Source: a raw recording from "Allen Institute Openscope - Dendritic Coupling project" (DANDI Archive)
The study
Awake head-fixed mice, free to run on a wheel, view Gabor-patch sequences or natural movies they were habituated to, whose patterns are violated in later sessions. Two depths of a visual cortical area are imaged at once to ask whether coupling between apical dendrites and cell bodies depends on how well input matches predictions.

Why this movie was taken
It samples a session with occasional violations. Male mouse 631188 (Rbp4-Cre;Camk2a-tTA;Ai93, 150 days old), posteromedial visual area; GCaMP6f in layer 5 pyramidal neurons brightens when calcium rises with activity. Left panel: nominal depth 15 µm, aimed at apical dendrites. Right: 300 µm, aimed at cell bodies. A bright cell can ghost at the same spot in the other panel. The clip runs 0 to 44.41 s, 160 frames, each averaging 3 raw frames (10.7 Hz), so about 0.28 s apart. Gabor sequences (four 0.3 s images, then 0.3 s blank, every 1.5 s) run throughout; surprise sequences at 7.9-12.1 and 25.9-30.1 s. Running speed reads 0 throughout. Motion-corrected and denoised by the authors; contrast fixed separately per panel; orientation may be rotated or mirrored; scale not recorded.

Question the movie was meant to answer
Does activity in either plane change over time, where, and does it differ between regular and surprise sequences or between planes?

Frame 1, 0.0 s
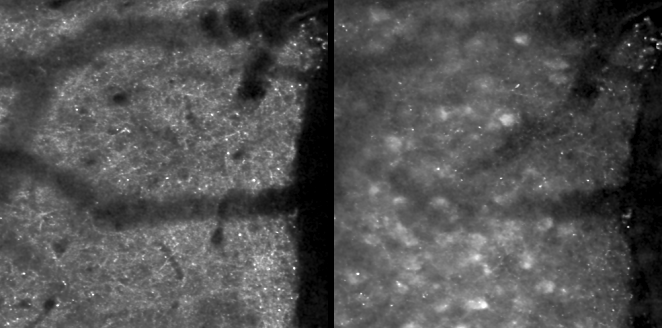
Layer 5 pyramidal neurons of the posteromedial visual area are filmed at two points along their length. Their cell bodies sit deep, and each sends an apical dendrite up to branch as a tuft just beneath the brain surface. In cortex generally, bodies and basal dendrites receive much of the feedforward and local drive, whereas tufts receive long-range feedback that may carry predictions. Tuft input can trigger dendritic calcium spikes, and backpropagating spikes can carry somatic firing upward, so activity in the two compartments may be coupled or partly independent. The experiment asks whether violating a familiar Gabor sequence alters either one.

In the superficial plane, GCaMP6f fills a dense mesh of fine processes and bright puncta, as expected of intermingled tufts, interrupted by unlabelled vessels that carry blood across the cortical surface. In the deeper plane, rounded somata, softened by scattering, lie among small puncta. About half of these puncta sit exactly where superficial ones do and are probably bleed-through; the rest may be dendrites or axons crossing the plane. The dark bands there echo the surface vessels, which shadow the tissue below.

The mouse is stationary and the sequence is still regular. A few somata stand out, including one in the close-up, but a single frame cannot separate elevated calcium from strong indicator expression, so this is only a baseline.

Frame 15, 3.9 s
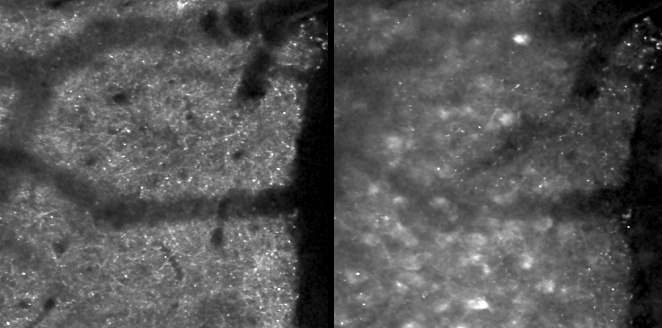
Individual layer 5 neurons fire at their own moments during the regular sequence, over a background of weaker activity shared by both planes. In the deep plane, a soma at the lower edge peaks at 0.8 s, dips by 1.4 s, peaks again at 2.0 s and then declines, probably two bursts of spikes that GCaMP6f smooths into rises and decays. The peaks are 1.1 s apart, shorter than the 1.5 s sequence period. A soma near the upper edge, moderately bright from the start, rises steeply at 3.6 s and peaks at 3.9 s.

A superficial process near the upper edge brightens over the same two frames. It does not overlie that soma, so it is not a simple ghost; it could be the same neuron's dendrite, but one coincidence cannot show that. By contrast, a superficial cluster that flares at 0.6 s has a match at the same deep spot and is probably bleed-through there.

The diffuse signal between resolved structures swells by several percent in both planes at 2.5 s and again from 3.4 s. Such neuropil signal sums many processes from many neurons (PMC5519560), so this is probably weak, widely shared activity. No violation has occurred yet.

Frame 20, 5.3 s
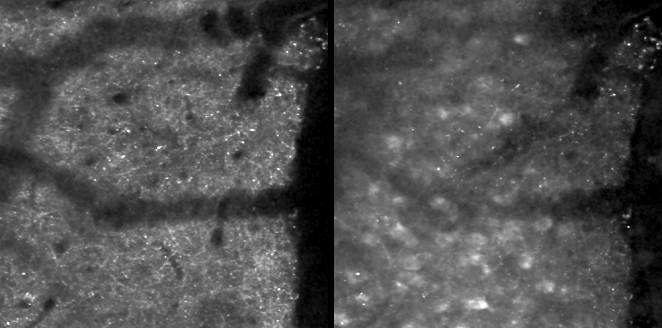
Layer 5 neurons keep firing briefly and mostly one after another, but at 4.7 s a short rise spreads across the whole tissue. The diffuse signal climbs to about 12% above its usual level in both planes and is back to baseline by 5.3 s. It spans tufts, somatic neuropil and even the blur over vessels, so many neurons were probably active together during the still regular sequence; one such rise cannot be tied to an image.

The soma near the upper edge has lost most of its latest calcium rise within about half a second, as expected when a burst ends and calcium is cleared, and the superficial process that flared with it is already dim at 4.2 s. The lower-edge soma peaks again at 4.2 s, 2.2 s after its previous peak, so its bursts are irregular.

A third soma, in the left part of the deep plane, brightens at 4.7 to 5.0 s and fades by 5.3 s. A short superficial process below the main vessel lights up in step, but well to the side, so a link is only a guess. At 5.0 s a compact superficial cluster near the lower left flares above a rounder deep spot that gains a comparable signal. Bleed-through contributes, but a real deep source is not excluded.

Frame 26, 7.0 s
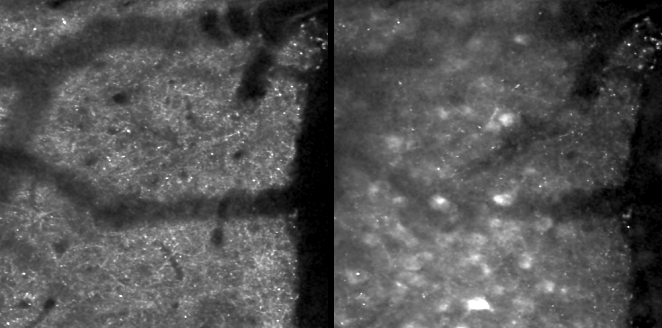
One layer 5 neuron fires a burst strong enough to show its calcium in both the soma and an attached process, probably a proximal dendrite. At 5.6 s the process has reached about 60% of its peak and the wedge-shaped soma about 40%; both peak at 5.9 s, and the process also fades sooner. Backpropagating spikes opening calcium channels could explain this, since a thin dendrite's high surface-to-volume ratio lets calcium change quickly, but a dendritic origin is not excluded. The cell is not alone: a second soma near the upper edge peaks at 6.1 s and a compact deep structure farther right at 5.9 s, so several neurons were active within about half a second. The soma beside the wedge-shaped cell, bright throughout, rises a little more at 6.7 to 7.0 s.

At 7.0 s, two somata beneath the vessel shadow and the lower-edge soma brighten together, about a second before the first violation. The diffuse signal around them in the lower deep plane gains about 9% in one frame while the tuft mesh barely changes, so this shared event is mainly at the depth of the cell bodies. Superficially, only a small spot beyond the upper vessel and a short process above the left part of the main vessel brighten. Small groups can therefore coincide during regular sequences, through shared input or chance.

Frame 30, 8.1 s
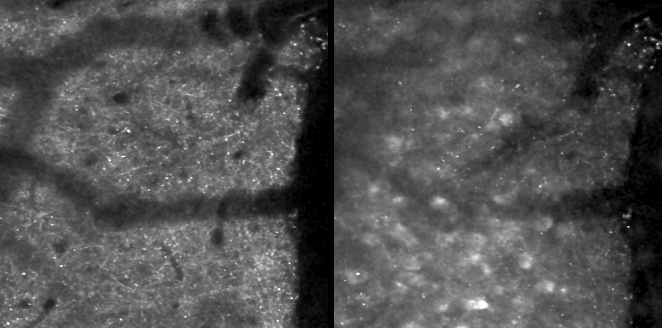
The coincident burst breaks up as each layer 5 neuron follows its own course. The left soma beneath the vessel shadow keeps gaining calcium until 7.3 s, more than doubling its rise, while its neighbour across the shadow has almost levelled off. The neighbour has lost two thirds of its rise by 7.5 s; the left soma still holds about a quarter of its own at 8.1 s. The left neuron probably fired its strongest spikes later, so any shared input did not drive the group in strict unison. The lower-edge soma stays near its peak until 7.5 s and then fades more gradually.

A short superficial process above the left part of the main vessel peaks at 7.3 s with the left soma, then is dim by 7.5 s. It lies well away from the soma, and no deep spot beneath it flares, so it is not a ghost. It could be that neuron's tuft branch, cleared faster because it is thin, but other cells fired at the same moment, so one match is weak evidence.

The surprise sequence began only about 0.2 s ago, and these declines started before it, so they are not a violation response; neither plane yet shows a broad onset.

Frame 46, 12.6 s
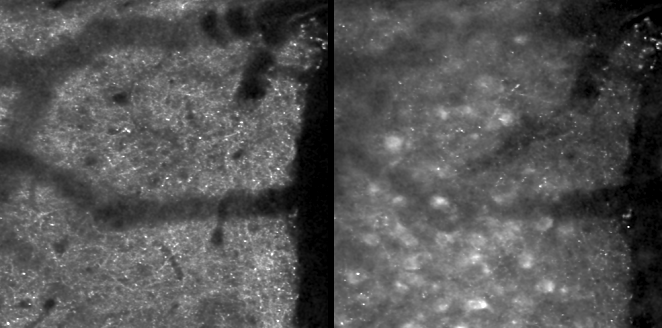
The first surprise block passes without a common response in either compartment: from 8.9 to 12.0 s the diffuse signal stays within about 3% of its usual level in both planes, while single layer 5 neurons and one tuft branch become active at separate moments. A deep soma below the left part of the vessel shadow, at the place of the cell that fired at 4.7 to 5.0 s, peaks at 8.9 s and has lost most of its rise by 9.5 s, consistent with a brief burst. It therefore fires about equally strongly in regular and surprise sequences.

A superficial dendrite brightens along its length at 9.2 to 9.5 s and is dim by 9.8 s. It was already visible at 8.1 s, so this is a rise on a resting signal, from local input, a dendritic spike or backpropagating spikes. Its faint twin at the same deep location is probably bleed-through, and no soma clearly flares with it.

From 12.3 s, just after the block, the diffuse signal begins to climb in both planes. By 12.6 s a far-left soma and the left soma beneath the vessel shadow are both brighter, and the superficial process that peaked with the left soma at 7.3 s brightens with it again. Resumed regularity could contribute, but similar rises occurred before any violation.

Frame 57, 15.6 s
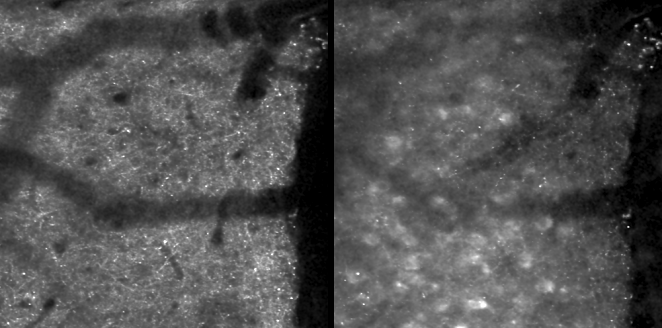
The tissue goes through its longest shared rise so far as the regular sequence resumes. The diffuse signal peaks at 13.4 s, about 11% above its usual level among the tufts and 12 to 16% in the deep plane, and returns to near that level by 15.6 s. Earlier shared rises lasted well under a second, so this one probably reflects a longer spell of raised population activity. It starts just after the violations end, so it could follow resumed regularity, a change of arousal or chance; the mouse does not run, and one occurrence cannot decide.

Single neurons ride on it at different times. The far-left soma and the left soma beneath the vessel shadow both peak at 12.8 s and dim by 13.7 s, as spiking ends and calcium is cleared. The superficial process that follows the left soma is bright at 12.6 to 12.8 s and dim by 13.1 s; a second agreement makes it a better candidate for that neuron's tuft. The lower-edge soma peaks at 14.0 s. A soma in the lower-left part of the deep plane and two smaller bright spots below it flare together at 14.8 s and fade by 15.6 s, probably separate cells sharing input, though chance remains possible.

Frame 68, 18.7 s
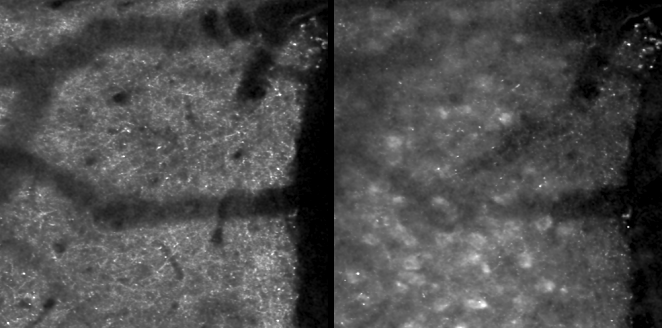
Layer 5 neurons fire isolated bursts, then take part in another brief shared rise during the regular sequence. Two cells are cut off by the lower border of the deep plane, both to the left of the lower-edge soma. The nearer one peaks at 16.5 s; the farther and stronger one is not distinct at 16.2 s, peaks at 16.8 s and has lost most of its signal by 17.3 to 17.6 s, consistent with short bursts and calcium clearance.

From 17.3 s the diffuse signal climbs in both planes to about 4 to 7% above its usual level at 17.9 s, then drops by roughly a tenth by 18.7 s. At the peak, about nine superficial spots flare at once, scattered across the mesh. They include the compact lower-left cluster that flared at 5.0 s, and the deep spot below it gains less than half as much, as bleed-through would. Many tuft branches were therefore briefly active together, with no violation to explain it.

The left soma beneath the vessel shadow and the puncta along the small dark vessel also dim by 18.7 s, as part of the same field-wide fall.

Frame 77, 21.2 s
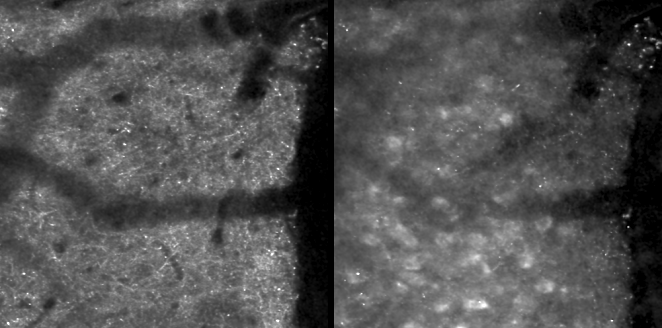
Layer 5 neurons are mostly quiet as the regular sequence continues, with one clear somatic burst. A soma near the upper edge of the deep plane, toward the right, is indistinct at 19.0 s, brightens at 19.6 s and has largely faded by 20.1 to 20.4 s, consistent with a short burst of spikes followed by calcium clearance.

At 19.6 s a short row of superficial puncta also lights up, then is dim by 20.1 s. It lies well to the side of that soma, so bleed-through is unlikely. The puncta could be part of an obliquely running dendrite of the same neuron, but a few other superficial spots brighten in the same frame, so common input or chance would look the same. At 19.8 s the superficial process at the upper edge brightens slightly while the upper-edge soma that fired with it at 3.9 s stays at rest, so the two do not always go together.

The diffuse signal is low for most of the interval, then rises by about 8 to 10% in both planes within half a second to a small peak at 21.2 s. The shared rises have come at irregular intervals, which does not suggest a rhythm set by the 1.5 s sequence.

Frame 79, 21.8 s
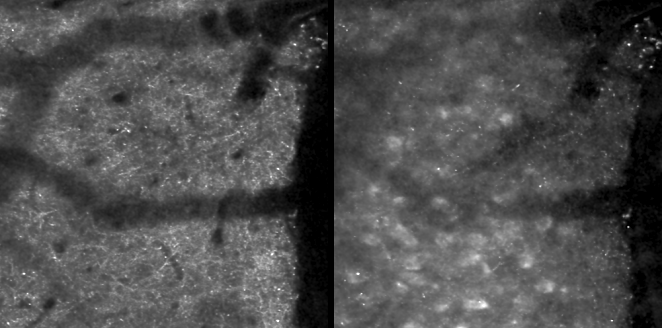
The small shared rise at 21.2 s is already ending: over these 0.6 s the diffuse signal falls by about 8 to 10% in both planes. The fall is too quick and too even across tufts and deep tissue to belong to one cell, and bright spots at the dark margin of the field keep their brightness, so the illumination did not change. It probably marks many neurons falling quiet together, with GCaMP6f reporting the calcium clearance.

No soma or tuft branch fires a clear burst of its own. The soma below the left part of the vessel shadow that fired at 8.9 s gains slightly at 21.5 s, too little to call a burst. The somata at the lower edge and beneath the vessel shadow change only with their surroundings, so what remains probably reflects resting calcium and indicator expression, although slow, sustained firing could also contribute. One soma just below the vessel shadow has a dimmer centre and brighter rim, consistent with GCaMP6f filling the cytoplasm but being largely excluded from the nucleus.

The quiet that follows gives a baseline about 4 s before the second surprise block.

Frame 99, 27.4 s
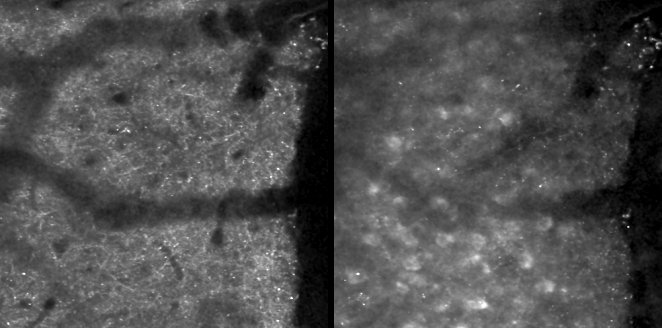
The second surprise block begins with one clear response-like event in a single layer 5 neuron rather than a shared change across the population. A soma in the far-left part of the deep plane, just below the vessel shadow, stays modestly bright through 25.4 s, stands out at 26.5 s, about 0.6 s into the block, and has partly faded by 27.4 s. This fits a short burst of spikes followed by calcium clearance. A thin process beside it, pointing away from the vessel shadow's centre, also becomes easier to see and is perhaps a proximal dendrite sharing the calcium rise.

The timing allows a violation response, but similar isolated bursts occurred during regular sequences, so one event cannot separate surprise from chance. By 27.4 s another soma beneath the shadow has a slightly clearer rim, too small a change to call a transient.

The tuft mesh shows no matching flare, and most somata remain near the quiet baseline seen before the block.

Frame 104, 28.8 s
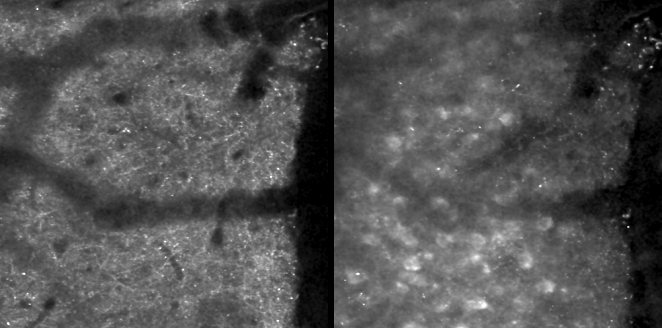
A second layer 5 neuron fires during the surprise block, with a strong somatic transient. This soma, in the lower-left part of the deep plane, is near its resting level at 27.7 s, brightens along its lower rim at 27.9 s and fills with signal at 28.2 s, about 2.3 s into the block. It has lost half of that rise by 28.5 s and keeps about a third at 28.8 s. This fits a brief, strong burst of spikes followed by calcium clearance. A small spot beside it stands out slightly at 28.5 to 28.8 s, perhaps a process or a neighbouring cell.

The superficial plane shows no flare with it, so a coupled tuft event, if any, is too weak to see or lies outside the imaged area. Two cells firing about 1.7 s apart could be selective responses to surprise or ordinary sparse firing.

By 28.8 s the diffuse signal has risen by about 5% among the tufts and 5 to 9% in the deep plane. It is the clearest shared rise within either surprise block, but it comes nearly 3 s after onset and is smaller than several seen during regular images, so it is weak evidence for a violation response.

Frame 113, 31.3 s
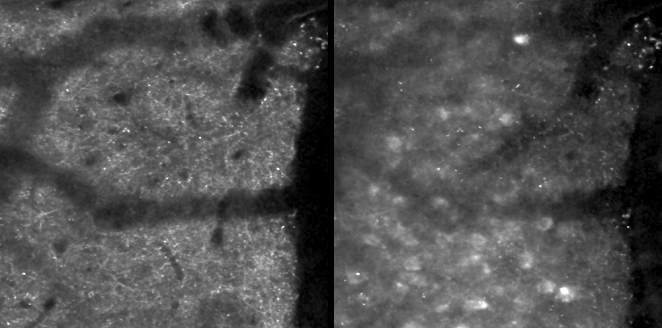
A layer 5 neuron near the upper edge of the deep plane fires the strongest burst yet, just after the surprise block ends. Its soma is barely visible at 30.2 s, very bright by 30.4 s, brightest at 30.7 s and still holds about 40% of its rise at 31.3 s, so it probably fired many spikes and its calcium takes longer to clear. The superficial process at the upper edge that brightened with it at 3.9 s lights up again at 30.4 to 30.7 s. The soma's own ghost appears separately, directly above it, so the process is a different structure. Two joint events, the two largest for each, make it more likely that they belong to one neuron, though which led cannot be resolved.

The tufts are widely engaged as well: between 30.4 and 31.0 s up to nine superficial spots flare at once, scattered across the mesh, and the diffuse signal gains about 4% superficially and up to 13% in the upper deep plane. This begins at the end of the block, but a similar scatter of tuft flares came at 17.9 s during regular images.

Within the block, a soma beneath the right part of the vessel shadow brightens at 29.6 s while puncta along the small dark vessel flare; both fade by 30.2 s. A soma near the lower right lights up by 31.3 s. Surprise, resumed regularity or chance could explain this timing.

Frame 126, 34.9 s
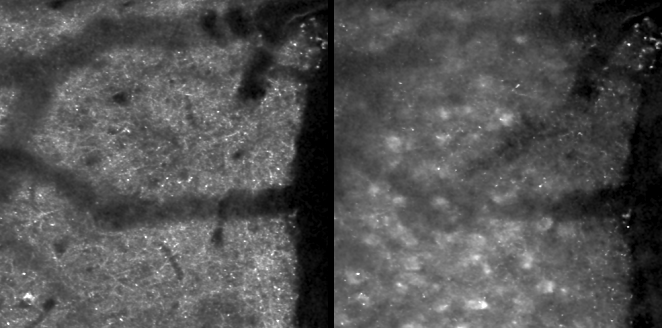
The burst that followed the surprise block ends, and one superficial dendrite and one deep soma then fire in step. The upper-edge soma keeps about a fifth of its rise at 31.8 s and is dim by 32.4 s. The lower-right soma, very bright at 31.3 s, shrinks to a small spot by 31.8 s, so its burst was probably short.

Below the left part of the main vessel, a superficial dendrite with branches radiating from one point brightens at 32.4 s, peaks at 32.7 s and fades by 33.0 s. A soma in the far left of the deep plane follows the same course. The two lie well apart, so neither is the other's ghost, and neither has shown an event as large before. They may be one neuron whose tuft and body were coupled by backpropagating or dendritic spikes; in primary visual cortex nearly all tuft events are also seen in the soma (PMC6974354). The soma rises again at 33.5 s with almost no change in the dendrite, as expected if weaker firing fades on its way up.

Puncta beside the small dark vessel flare at 33.8 s and are dim by 34.4 s. At 34.9 s the compact lower-left cluster lights up, with a much weaker deep match that is probably bleed-through, as the diffuse signal rises by about 5%.

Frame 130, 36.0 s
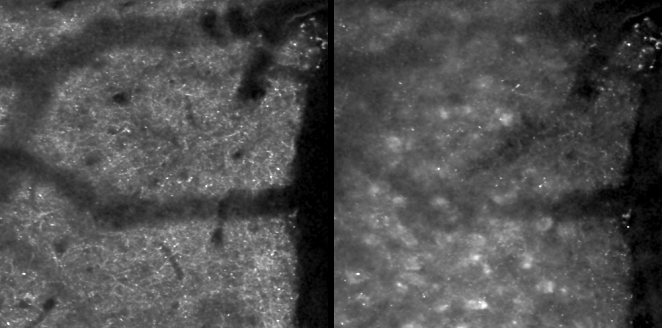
The superficial event that began the interval is over within about 0.3 s, and layer 5 then falls quiet. The compact tuft cluster near the lower left, bright at 34.9 s, has lost most of its rise by 35.2 s and is indistinct by 35.5 s. This fits a short calcium rise in one dendritic branch, cleared fast from a thin process. The spot at the same place in the deep plane gained only about a fifth as much, so it is probably bleed-through rather than a coupled soma.

A small cluster of strands above the vessel shadow in the deep plane peaked slightly earlier, at 34.6 s, and fades over the same few tenths of a second. Its branched shape suggests dendrites rather than a soma. The near-coincidence could reflect one cell, common input or chance. A few superficial puncta flare at 35.2 s, separately from both.

The diffuse signal, about 4% raised at 34.6 to 34.9 s, falls below its usual level in both planes by 35.5 s, so these local events came during a weak shared rise. Nearly 6 s after the surprise block, neither compartment shows a lingering change.

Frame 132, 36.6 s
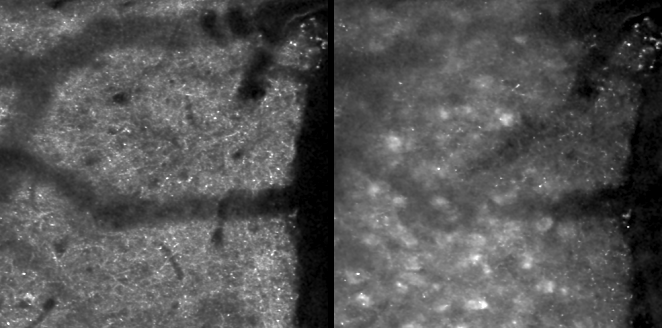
The lull ends with a shared rise in both planes, during regular images about 6.5 s after the surprise block. Between 36.0 and 36.6 s the diffuse signal climbs by about 9% among the tufts and 11 to 15% in the deep plane. This points to many neurons becoming active together, without a violation to explain it.

A few structures stand out from it. In the deep plane, the far-left soma above the vessel shadow, last active at 12.8 s, rises modestly at 36.6 s, consistent with a few spikes, and the soma beside the wedge-shaped cell begins to brighten.

Near the lower left, both planes flare at the place of the tuft cluster, but the roles are reversed from 34.9 s: the deep spot gains more than twice as much as the superficial one. The source is therefore probably a deep soma or dendrite, and the superficial change its ghost. Two different structures seem to share this spot, one at each depth, so the two flares 1.7 s apart are not one branch firing twice.

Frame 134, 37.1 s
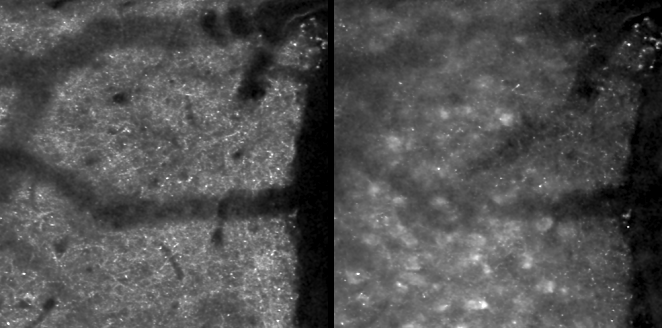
The shared rise ends within about half a second: the diffuse signal in both planes is back near its usual level by 37.1 s, so the population was briefly active together rather than switching to sustained firing. The far-left soma above the vessel shadow has already returned to baseline at 36.9 s, which suggests only a few spikes whose calcium was quickly cleared.

The soma beside the wedge-shaped cell follows a slightly later course. It peaks at 36.9 s, when the far-left soma is already quiet, and has lost most of its rise by 37.1 s, so the neurons that join a shared event do not fire in unison.

The lower-left deep spot has lost about three quarters of its rise at 36.9 s, and its superficial ghost is gone in the same frame, as bleed-through from a deep source would be. Seven seconds after the surprise block, neither plane keeps a lasting change.

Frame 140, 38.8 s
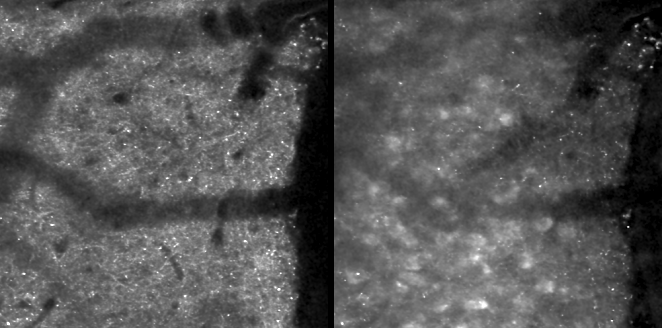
Layer 5 shows no strong somatic burst over this 1.7 s of regular sequence, but activity shared by the whole tissue rises twice. The diffuse signal is about 5 to 6% above its usual level at 37.4 to 37.7 s, dips by 38.0 s and reaches 6 to 9% at 38.8 s, in tufts and deep tissue alike. The peaks are 1.4 s apart, close to the sequence period, but earlier rises came at irregular intervals, so these need not follow the images.

Small local events ride on the first rise: a small superficial spot in the lower part of the mesh flares at 37.7 s with no deep soma clearly matching it, and the soma beside the wedge-shaped cell brightens slightly. A soma within the right part of the vessel shadow has a slightly clearer rim at 38.8 s, but it does not rise clearly above its surroundings, so this is probably the shared rise seen through it. The far-left soma stays at baseline.

Most somata thus change only with the tissue around them: population activity fluctuates in a mouse sitting still, with little strong firing in any one resolved cell.

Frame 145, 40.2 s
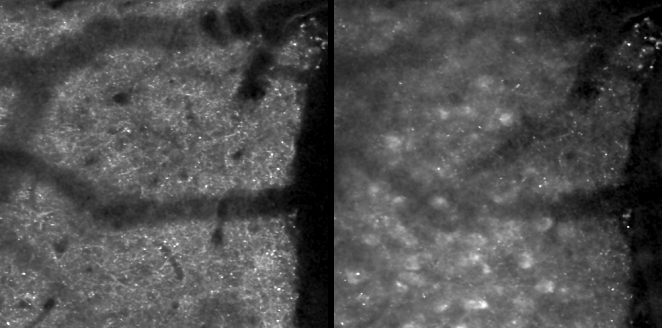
A further shared rise comes and goes, while the somata fire no strong bursts of their own. The diffuse signal falls back by 39.1 s, climbs again to about 7 to 10% above its usual level at 39.7 s in both planes, and has dropped slightly below that level by 40.2 s. The soma within the right part of the vessel shadow loses its clearer rim with the first fall, which supports reading it as part of the tissue-wide fluctuation rather than a burst of its own.

In the tufts, two structures flare at the peak, at 39.7 s: the compact lower-left cluster and the puncta beside the small dark vessel. The cluster's deep match gains less than a third as much, so this time the source is superficial. Both structures have been active before during shared rises or alone, which suggests branches recruited repeatedly by input common to many neurons, though cell bodies outside the imaged plane could also drive them.

The radiating dendrite below the main vessel stays visible but gains no signal, so its event at 32.4 to 32.7 s has not recurred. Ten seconds after the surprise block, the images evoke no consistent response in either plane.

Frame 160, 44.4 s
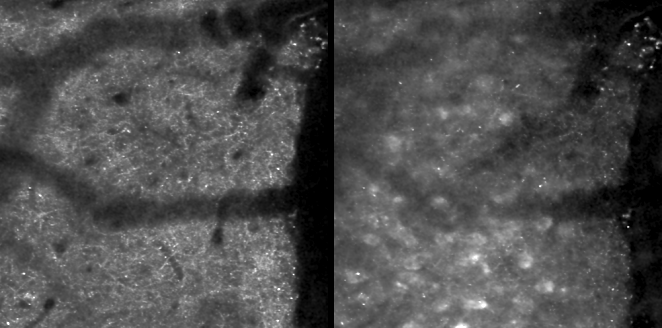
Layer 5 ends the recording as it began, with a few neurons firing briefly over shared, low-amplitude fluctuations. After a quiet stretch around 41 s the diffuse signal rises again by several percent in both planes at 42.5 to 43.0 s. At 42.5 s the left soma beneath the vessel shadow brightens clearly and the far-left soma above it slightly; the first has lost most of its rise by 43.0 s.

The superficial process above the left part of the main vessel flares with the left soma again, strongly at 42.5 s and weaker at 42.7 s. It has now brightened at all three of that soma's bursts, at 7.3, 12.6 to 12.8 and 42.5 s, and at almost no other time, without overlying it. This is the best evidence in the clip that one neuron's body and tuft were active together, though the frame interval hides which led.

At 44.1 s a cell cut off by the lower border lights up, probably the nearer of the two active at 16.5 to 16.8 s, and a soma in the lower middle of the deep plane also brightens.

Across the clip, bursts and shared rises occurred in and after surprise blocks but also during regular images, so this recording shows no clear violation response in either compartment.

